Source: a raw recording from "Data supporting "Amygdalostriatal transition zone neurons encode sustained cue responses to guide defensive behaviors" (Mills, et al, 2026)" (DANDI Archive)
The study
The authors image calcium in Drd1a- or Drd2-expressing neurons of the amygdalostriatal transition zone (ASt), between the amygdala and the tail of the striatum, in freely moving mice during tone discrimination or contextual fear conditioning. They ask how these neurons represent threat and reward cues and how this relates to defensive behaviour.

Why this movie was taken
It is one of many recordings, not chosen for what it shows, and may be uneventful. Male Drd2-Cre mouse J917 is in the unconditioned (control) context on day 4 of contextual fear conditioning; other files show the conditioned context. One-photon head-mounted Miniscope; the calcium indicator (unnamed) brightens when a neuron is active. Left: fluorescence, mostly out-of-focus glow. Right: change from each pixel's baseline (30th percentile in this clip), smoothed, diffuse background subtracted; active cells would be bright spots, paired light and dark edges are residual motion. Five raw frames averaged per frame, about 0.34 s apart, 0 to 59.57 s, starting 244 s into the recording. Authors' motion correction; fixed contrast; cropped and enlarged; possibly rotated or mirrored. Scale not recorded. No stimuli logged; behaviour not shown.

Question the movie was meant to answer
Do Drd2-expressing ASt neurons change their calcium signal while the mouse is in the control context, and if so where, when and for how long?

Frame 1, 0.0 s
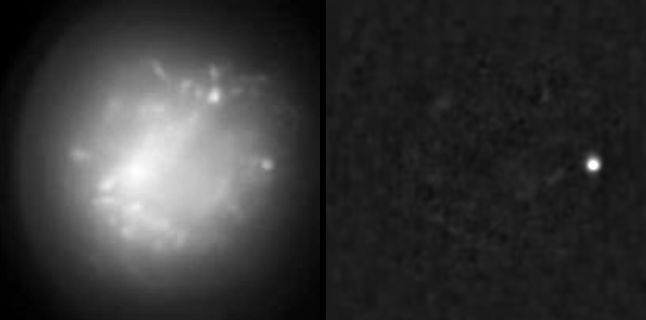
The Drd2-expressing neurons of the ASt are probably mostly striatal-type spiny projection neurons, GABAergic cells that elsewhere in the striatum rest at a strongly negative potential and fire only when enough excitatory input converges on them. When they fire, calcium enters through voltage-gated channels and binds the indicator, then is pumped out or buffered over a second or more, so each bright episode is a slow, smoothed trace of spiking. The ASt lies where sensory and amygdala-related signals can meet, and this recording asks how often these cells become active in a context not paired with shock, as a comparison for the conditioned one.

At the start, one neuron near the edge of the imaged field is already strongly active: a compact, soma-like spot stands far above its own baseline, without the paired dark edge that motion would leave. Its calcium rise began before this clip, so its onset cannot be timed. The other bright cells and processes in the raw fluorescence barely register as change, so they are near their baselines; their brightness probably reflects resting indicator, though steady activity would also be hidden by a baseline taken from this clip. Activity is therefore sparse, with no sign of a population-wide response.

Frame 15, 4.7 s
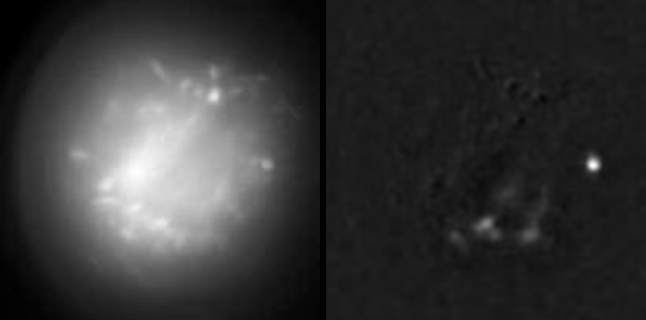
The ASt population is active in turns: a few Drd2 neurons raise their calcium within seconds of each other, while most stay near baseline. The neuron at the field edge is still gaining calcium as the clip opens: its raw fluorescence above background rises by more than half to a peak near 1.0 s, then declines smoothly through 4.7 s, as expected if firing slowed and calcium was being cleared. A streak pointing toward it, with a diffuse patch at its far end, rises and peaks with this soma and is gone by about 3 s. This fits its dendrite, since thin processes probably clear calcium faster than somata, though part of another, out-of-focus cell is possible. A small spot along the lower margin brightens for about a second at the same time.

On the opposite, lower side of the tissue, one spot peaks near 2.0 s and a neighbour near 3.0 s, with a faint process above them; both have weakened by 4.0 s. By 4.7 s a third soma, adjacent to the first two, has lit, and another spot with its own process has appeared farther along. Nearby neurons probably share excitatory input, though blur prevents a cell count. Paired light-dark edges among the upper cells are motion, not activity.

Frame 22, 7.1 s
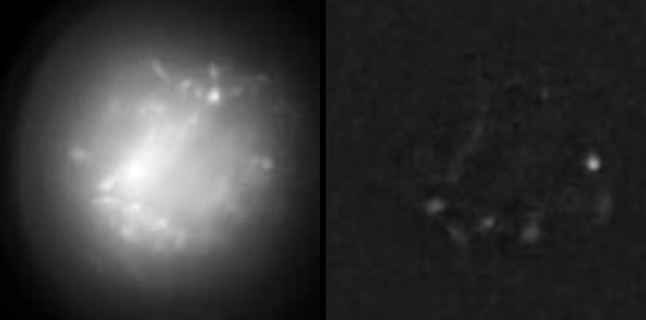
The lower cluster of Drd2 neurons completes a short burst of activity, and firing then shifts to other cells. The neuron that lit at 4.7 s peaks at 5.0-5.4 s, brightens in the raw fluorescence too, and fades to a weak spot by 7.1 s, falling with a time constant of about 1 s, as expected if a brief spike burst ended and calcium was cleared. Its smaller neighbour peaks with it and fades as quickly. Farther along, the process dims by about 6 s while its presumed soma stays lit, consistent with faster clearance in thin processes.

The edge neuron loses brightness much more slowly, along a smooth decline with a time constant near 5.6 s. Calcium clearance need not take so long here, so either its firing tapers off or this cell buffers and clears calcium more slowly than its neighbours.

A faint process on the far side of the cluster appears from about 5 s, with a small patch at its lower end, and by 6-7 s its glow extends well inward. By 7.1 s a new spot has lit up near that patch, about two seconds after it, with a dim patch below the edge neuron. Whether the process belongs to the new spot is unclear.

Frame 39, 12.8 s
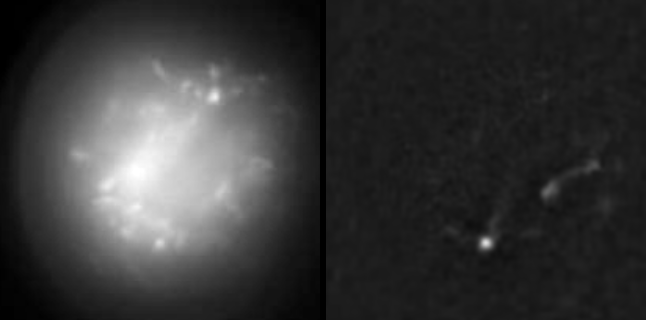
The Drd2 population passes through a near-silent lull and then re-engages through different cells. The neuron that was lighting up on the far side of the lower cluster peaks around 7.7 s and is almost back to baseline by 10.1 s, a short burst followed by calcium clearance. The patch below the edge neuron rises over the same second or two but fades more slowly, while the edge neuron nears its baseline by 11.8 s.

Between 11.8 and 12.8 s, a compact soma-like spot at the bottom of the cluster and a faint process leading up from it brighten together, so spikes probably carried calcium into both soma and dendrite. A second patch also lights up, joined by a curved process that runs to the edge neuron's position. This resembles the early streak, but the patch lies closer to the edge neuron than the early diffuse one, which stays dark, and the edge soma only continues its slow decline. The curved process therefore more likely belongs to a separate cell centred on this patch, and the early streak can still be the edge neuron's own dendrite. Shared input could explain the joint onset, but so could chance.

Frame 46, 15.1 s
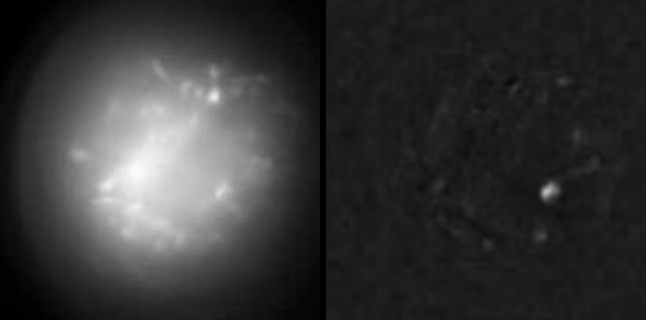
The cell that was lighting up at 12.8 s now carries most of the visible activity, while the lower Drd2 neuron finishes its burst. The diffuse patch sharpens into a compact, soma-like body, brightest around 14.1-14.8 s and also brighter in the raw fluorescence. Its curved process peaks earlier, near 13.5 s, and is faint by 15.1 s. This supports a separate neuron with its own dendrite. The soma probably peaks later because its larger volume fills and clears calcium more slowly; firing that continues, or dendritic input that came before it, could add to the lag.

The lower soma fades steadily from 12.8 s to a faint spot by 14.5 s, with a time constant under a second, and its process is lost within the first second, which again fits faster clearance in thin processes. Farther along the lower margin another compact spot fires briefly, rising between 14.1 and 14.8 s and already declining at 15.1 s. Weaker spots in the upper group and above the curved process by 14.1 s are probably small or out-of-focus responses, so activity remains sparse and staggered.

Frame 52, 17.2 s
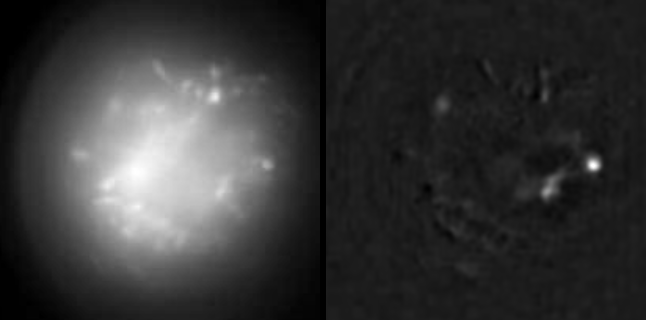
The edge neuron, the one already active when the clip began, is firing again, so one Drd2 cell can be recruited repeatedly within seconds even in the control context. Its soma is barely above baseline at 16.2 s, clear at 16.8 s and still brightening at 17.2 s, when it also stands out in the raw fluorescence. Since its raw fluorescence climbs in every frame, this probably reflects a train of spikes, each adding calcium before the last is cleared.

The neighbouring compact cell fades until about 16.2 s and then holds level. The straight streak pointing to the edge neuron brightens severalfold in step with the edge soma, and the diffuse patch at the streak's far end starts to return. This repeats the opening pairing of streak, patch and soma, and it strengthens the reading that they are the edge neuron's dendrite and blurred branches, overlapping the second cell; two cells sharing input remain possible.

Across the field, another neuron, blurred and probably out of focus, rises from 15.5 s, peaks near 16 s and slowly fades.

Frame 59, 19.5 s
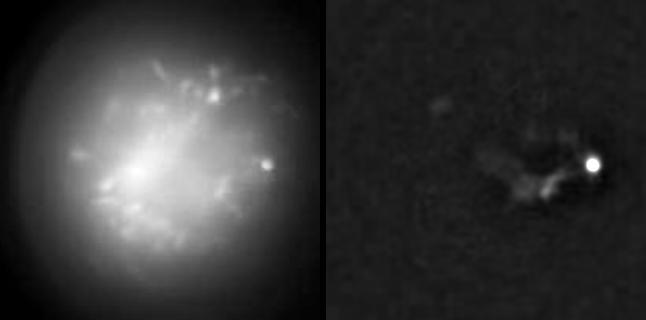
The edge neuron keeps firing and its calcium climbs further, so this second episode is a sustained spike train lasting about three seconds so far, not one brief burst. Its soma reaches the display limit in the change image by about 17.5 s, but the unsaturated raw fluorescence goes on rising in every frame to 19.5 s, with each step smaller than those at the start. Calcium entry therefore still exceeds clearance, and the two are approaching balance.

The streak pointing toward this soma stays lit while the compact body beside it dims slightly. The diffuse patch beyond strengthens, a fainter band extends farther inward from about 17.8 s, and weak patches persist above the soma, one with a hint of a thin link to it. This co-activity makes a blurred dendritic arbor of the edge neuron more plausible, lying across a second cell that was already fading when the episode began.

The out-of-focus neuron across the field slowly fades, and the lower cluster stays quiet, so activity remains local.

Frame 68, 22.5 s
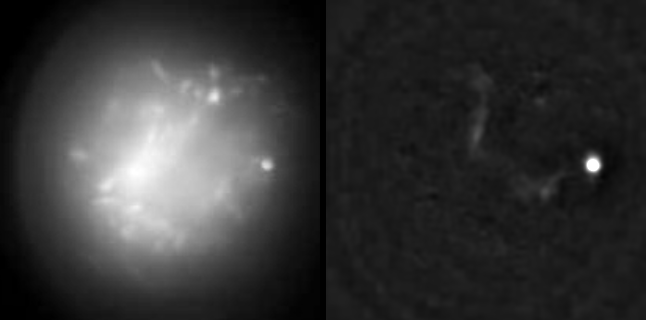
The edge neuron's calcium peaks near 21.3 s, about five seconds after firing resumed, and then turns down, with its presumed dendrites emptying first. The soma is still at the display limit at 22.5 s, but its raw fluorescence has by then lost about 15% of its rise. The streak pointing toward it and the diffuse patch beyond hold until about 21.5 s, then fall by about half or more within the same second; the fainter inward band is nearly gone by then. The opening episode followed the same order, with the streak lost before the soma. The spike train has probably ended or slowed sharply, with thin branches clearing calcium first, although a second, overlapping cell falling silent would look similar.

A long process farther inward lights up between 21.5 and 22.2 s, with a faint patch at its far end, and persists at 22.5 s. It lies along the upper course of the process that glowed faintly at 6-8 s, so the same element is probably active again, now more strongly. It lacks a paired dark edge, so it is probably a dendrite filling with calcium rather than motion. No clear soma shows, so its cell may lie out of focus. The out-of-focus neuron across the field has returned near baseline.

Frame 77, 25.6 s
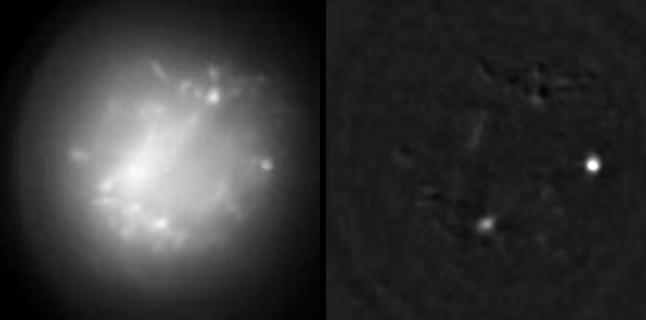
The edge neuron's second episode is now winding down, while brief activity appears in other Drd2 cells. Its saturated core shrinks steadily and the soma dims in the raw fluorescence, so calcium is falling, but it is still far above baseline at 25.6 s. It falls at nearly the pace of its first decline, with a time constant near 6 s both times. Tapering firing would have to repeat itself closely to give this, so slow clearance or strong buffering in this cell is the simpler reading. The streak pointing toward it has gone by 23.6 s and only a weak spot remains at its far end, again with the soma outlasting the presumed branches.

The inward process loses its end patch by 23.6 s, yet its middle stays faintly lit to 25.6 s. Thin processes therefore do not all fall silent quickly here; continued input or firing could sustain this one.

Below the edge neuron, the small cell that fired briefly at 14.5 s lights again by 23.6 s, is brightest around 24.2 s, and is joined by a neighbour at 24.6 s; both are almost gone by 25.6 s. Between 24.9 and 25.6 s, the lower-cluster soma that fired at 5 s brightens sharply, in raw fluorescence too. Motion affects that frame, but probably cannot account for a rise this large.

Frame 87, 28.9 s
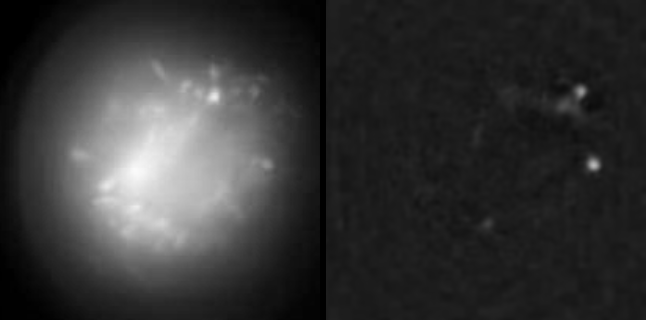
The lower-cluster Drd2 neuron fires a short burst and falls quiet, and activity then passes to the upper group. Its soma holds an intermediate level until 26.3 s, steps up by 26.6 s, stays bright at 27.3 s and is faint by 28.9 s. The step probably reflects a second volley of spikes adding to calcium not yet cleared. Motion edges fade by 27.9 s and may exaggerate the drop just before, but the soma is still above baseline and declining in the steadier frames, confirming a real response. It clears with a time constant just under 1 s, much as it did after its burst at 5 s.

Over the same interval the edge neuron dims only gradually, still along one smooth decline near 6 s, and remains clearly lit. Each cell thus repeats its own pace, which points to a lasting difference in calcium buffering or clearance between them more than to continued firing.

Between 28.3 and 28.9 s, a compact spot in the upper group lights up, also in raw fluorescence, with a diffuse patch beside it and a faint band reaching inward. This may be a soma with blurred dendrites, or several cells sharing input; an adjacent dark area leaves some motion contribution possible.

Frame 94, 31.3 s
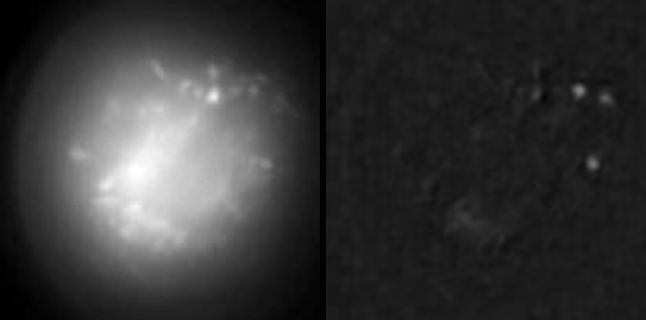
The upper-group Drd2 neuron completes a burst, and a neighbour becomes active as it declines. The first soma peaks at 29.3-29.6 s, also brighter in the raw fluorescence, then fades slowly but is still lit at 31.3 s. The diffuse patch beside it and the inward band are strongest around 29.3 s and nearly gone by 30.3 s. The dark flanks vanish with them while the soma persists, so motion cannot explain this response. Faster clearance in blurred dendrites would give this order, as would a brief response in separate, out-of-focus cells.

The neighbour, farther outward, is faint at 30.3 s and brighter by 31.0-31.3 s. Its onset may have been masked by the dark flank, so the lag between the two cells is uncertain; shared input remains possible.

The edge neuron keeps dimming gradually, and the lower-cluster soma reaches baseline by about 29.6 s. A diffuse patch emerges in that cluster at 31.0-31.3 s, but motion edges nearby make it tentative.

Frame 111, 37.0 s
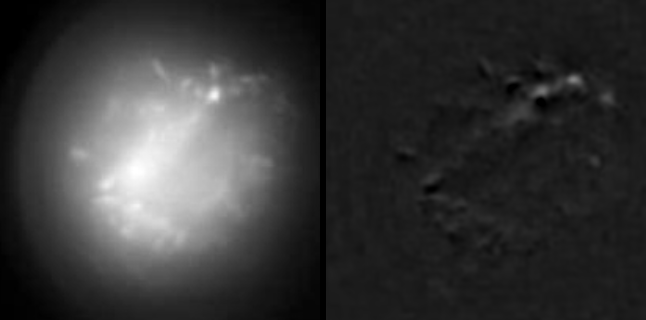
The Drd2 population settles into a second near-silent lull, then the upper group re-engages. The tentative patch in the lower cluster proves to be a real response: it strengthens by 32.3 s, when motion edges are slight, and fades gradually to a trace by 36.0 s. Its diffuse shape fits an out-of-focus cell or overlapping processes.

The upper soma is nearly gone by 35.0 s and its outward neighbour is faint by 33.3 s. The edge neuron declines smoothly but stays just above baseline at 37.0 s, about 20 s after its second episode began. Its whole fall follows a single time constant near 6 s, as its first did, so slow clearance or strong buffering explains the long tail better than continued firing.

At 37.0 s tissue motion produces paired edges across the field. The outward neighbour brightens again at its former place. Beside it, the bright upper spot lies about one soma width from the soma that fired at 28.9 s, farther than the measured tissue shift would carry it, and the band reaching inward takes a different course. A second upper cell is therefore probably starting to fire, though steadier frames are needed to confirm it.

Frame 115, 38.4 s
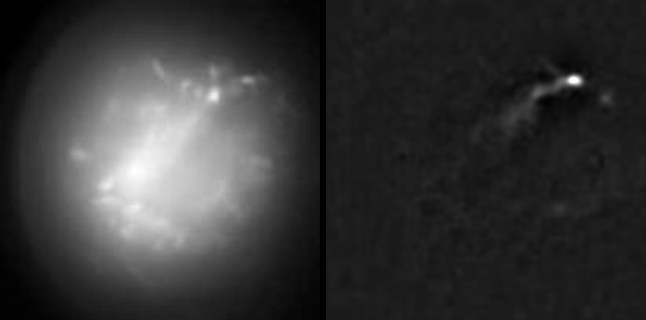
A second upper-group Drd2 neuron is firing, next to the one active at 28.9 s, which settles the doubt at 37.0 s. Its soma brightens in nearly every frame, stands out in the raw fluorescence, reaches the display limit by about 38.0 s and is still climbing at 38.4 s in the raw signal, while the motion edges across the field fade. It holds the same position, a soma width from the earlier cell, as the tissue steadies, so the difference is not motion. A climb lasting over a second probably reflects a spike train adding calcium faster than it is cleared.

A bent process, continuous with this soma, sharpens and leads into a diffuse inward band, which extends slightly farther by 38.4 s. Because both persist as the motion subsides, they are probably its dendrite and blurred branches, distinct from the patch and band seen with the first cell. An overlapping cell or shared input remains possible, since motion still affects the bend.

The outward neighbour fires a short burst of its own, peaking near 37.5 s at about the size of its first response and already declining by 38.4 s. The two begin almost together, so shared input is plausible, but only one of them keeps firing. The edge neuron is now close to baseline, while a faint patch below it at 38.4 s is tentative.

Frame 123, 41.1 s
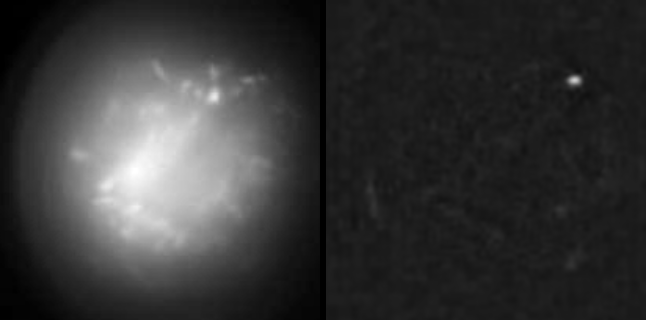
Two other Drd2 neurons fire a brief, nearly joint burst while the second upper-group neuron starts to wind down. The tentative patch below the edge neuron is a real response: it becomes a compact spot by 38.7 s, brighter in the raw fluorescence too, as a second soma lights in the lower cluster, at the place of the small cell that fired at 5 s. Both are brightest around 39.0-39.4 s and fade together with a time constant near 0.8 s, nearly gone by 41.1 s. Shared input is plausible, though a single coincidence cannot establish it. Their rapid decay shows that the indicator itself does not impose the edge neuron's long tail, so the difference lies in the cells, in their firing, buffering or clearance.

The upper soma peaks near 39.0 s, then dims but remains strongly lit at 41.1 s. Its presumed dendrite and inward band fade from 39.4 s and are lost by 40.7 s, the same branches-before-soma order as in its neighbour's burst at 29 s; a separate overlapping cell remains possible. A faint process on the far side and a weak patch below the paired cells emerge by 41.1 s, both tentative.

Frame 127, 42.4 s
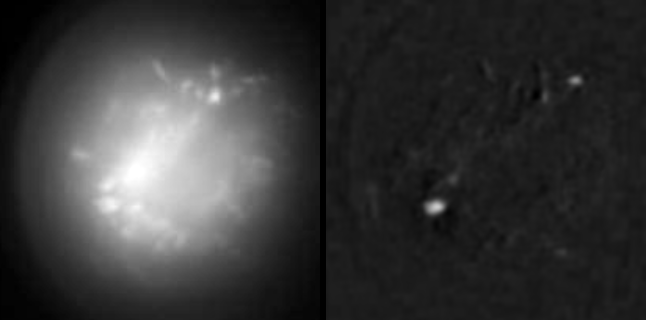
A Drd2 neuron on the far side of the lower cluster, the one that fired at 7-10 s, starts a second strong burst as the upper-group neuron winds down, so activity again passes between distant cells. The lower soma is silent at 41.4 s, faint at 41.7 s, and then climbs steeply through 42.4 s, when the raw fluorescence brightens too. Motion edges grow in the upper group meanwhile, and dark flanks suggest some motion at this soma, but they are too weak to explain its rise. Calcium entry is clearly outpacing clearance, probably during a spike train.

A small patch just inward brightens at 41.7 s, then levels off and dims slightly while the soma keeps rising, with a faint link between them by 42.4 s. The same patch lit before this soma's first burst, but then by about two seconds. A dendrite that merely fills sooner because of its small volume would not lead by so variable an interval, so local synaptic input to a dendrite, or a separate cell sharing input, is at least as likely.

The faint process on the far side proves real, brightest at 41.7 s before dimming. The upper soma dims steadily, and the weak patch below the earlier pair is lost.

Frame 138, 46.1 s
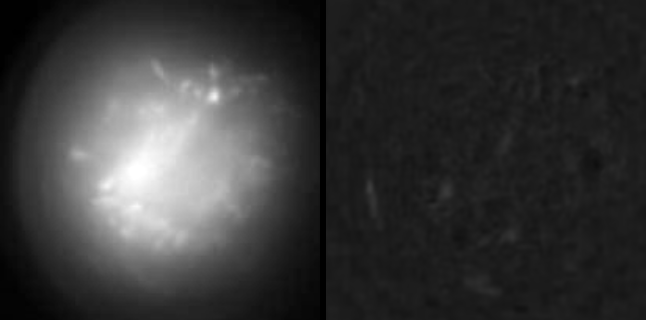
The lower-cluster Drd2 neuron ends a burst that lasted only a few seconds. Its soma stays bright to about 43.1 s, then fades quickly to a faint spot by 44.4 s and a trace by 45.4 s, with a time constant of 1.1 s, as after its first burst, so firing probably stopped abruptly and calcium was cleared within a second or two. The small inward patch is lost by 43.1 s, as expected for a dendrite emptying first, though a separate cell would look similar. The upper soma declines more slowly, to near baseline by 46.1 s.

Weaker activity moves along the lower margin. A spot there is lit at 43.1-43.8 s; at 44.4 s a diffuse patch with a curved process lights up nearby and fades over the next second or two, probably an out-of-focus cell and its dendrite. The thin process at the outer margin, first lit near 41 s, strengthens again from 45.4 s. Other patches at 46.1 s are tentative.

The edge neuron's soma sinks below baseline without a bright partner. Its raw fluorescence shows no matching drop, only the last of its slow decline, so its long activity has probably raised its calculated baseline and this need not mean inhibition.

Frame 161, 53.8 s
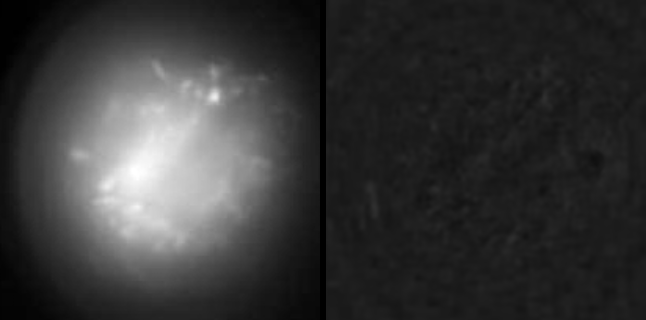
The Drd2 population enters its third lull, the longest so far in this clip: nearly all visible cells stay near baseline from 47.5 to 53.8 s. The tentative patches of 46.1 s are gone by 47.5 s, so any responses there were brief. Only weak signals interrupt the quiet, the clearest a faint spot on the lower margin, lit for about a second near 51 s at the place that lit at 43.4 s. Spiny neurons would be expected to fall quiet when converging input is too weak, but why it weakened cannot be read from calcium alone.

The thin process at the outer margin is the exception. It stays above baseline throughout, dimming to about half its peak by 50 s and recovering slightly near 52 s. This may be a small second calcium rise, although motion edges in the upper group at 52.5 s make that uncertain.

The edge neuron's soma stays below baseline throughout, while its raw fluorescence only creeps down toward a floor. This favours a baseline raised by its earlier long activity over transient inhibition, and implies that its calcium was still slightly elevated when I called it near baseline.

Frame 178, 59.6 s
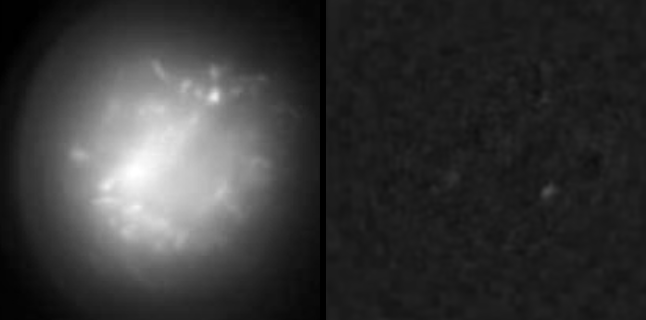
The lull ends as the compact Drd2 neuron near the edge neuron, the one that fired at 12.8-15.1 s, is recruited again. Its soma and curved process are dark at 54.9 s, begin to show at 55.2 s and are both clear by 55.5-55.9 s, also in the raw fluorescence, so calcium rose in both within about a second. The process then dims, is a trace by 57.6 s and lost by 58.6 s, while the soma fades slowly and is still lit at 59.6 s. This again fits faster clearance in a thin dendrite.

The edge soma stays below baseline throughout, and the process runs past it. The diffuse patch that lit with the edge soma in both its episodes stays dark. The two structures therefore separate: the curved process belongs to the compact cell, and the straight streak and patch go with the edge neuron.

A weak lower-margin spot comes first, by 54.2 s. Then the upper soma that fired at 28.9 s gives a small second response with the same patch beside it, brightest near 55.2 s, and another lower-margin spot follows at 55.5 s. The lower spots are gone by 56.5 s and the upper soma is faint by then. Activity in the control context thus remains sparse and staggered to the clip's end.

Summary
Drd2-expressing ASt neurons, probably mostly spiny projection neurons, stay quiet until converging excitatory input makes them fire. Spikes then admit calcium, which the indicator reports as a decaying signal. In this clip single cells or small groups took turns, and the population never responded together. The edge neuron was already active at 0 s, peaked near 1 s, declined by about 12 s, then fired again from about 16.5 s; its calcium climbed until about 21.3 s and took until nearly 40 s to fade. Lower-cluster neurons fired shorter bursts (1.3-8 s, 7-10 s, 12-14 s, 25-29 s, 39-41 s, 41.7-45 s). A compact inward neighbour of the edge neuron fired from 12.5 s and again from 55.2 s. In the upper group one neuron was active at 28.3-35 s and weakly at 55 s, and a second, next to it, from 37 to 46 s. Several cells were recruited twice or more. Near-silent lulls came around 10-12, 35-36 and 47.5-54 s. Presumed dendrites usually lost calcium before their somata, probably because thin processes clear it faster.

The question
Yes: individual Drd2 neurons change their calcium signal in the control context. Activity occurred at the edge (0 s, 21.3 s), in its inward neighbour (14.5 s, 55.9 s), in two upper cells (29.5 s; 39 s) and along the lower cluster (5 s, 27 s, 42.5 s). Episodes lasted from about one second to more than 20 s, including decay. The movie answers where and when clearly for the bright cells, but only partly overall: blur prevents a cell count, the change image saturates at the brightest peaks (the edge neuron's raw fluorescence does not), motion obscures weak events, and the clip-based baseline hides steady activity. It cannot show whether the context, movement or freezing drove any event, and a single clip per context cannot show whether the conditioned context differs.

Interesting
1. Each cell cleared calcium at its own repeatable pace. The edge neuron's two declines had nearly the same time constant (about 6 s), also seen in this mouse's conditioned-context clip, while lower-cluster cells took 0.8-1.2 s, burst after burst. This favours a stable difference in buffering or clearance over tapering firing, with moderate confidence; indicator level or cell type could underlie it. Paired electrical and calcium recording in slices would separate these.

2. A streak with a diffuse patch lit with the edge soma in both its episodes, and again in the conditioned-context clip, whereas the compact inward cell's curved process lit without that soma rising (12.8 s, 55.9 s). Two overlapping cells, each with its own dendrites, seem likely. Source separation over the whole recording, or sparse labelling with two-photon imaging, could test this.

3. Activity passed between distant cells, with lulls between. In other striatum, spiny and fast-spiking neurons are engaged in distinct subsets from moment to moment [PMC11057506]. Changing input, behavioural state or mutual inhibition through GABAergic collaterals could do this, but lulls not much longer than these could also arise by chance among this many events; confidence is low. Compare event timing with shuffled data and with behaviour, then silence some Drd2 cells and test whether others become more active.

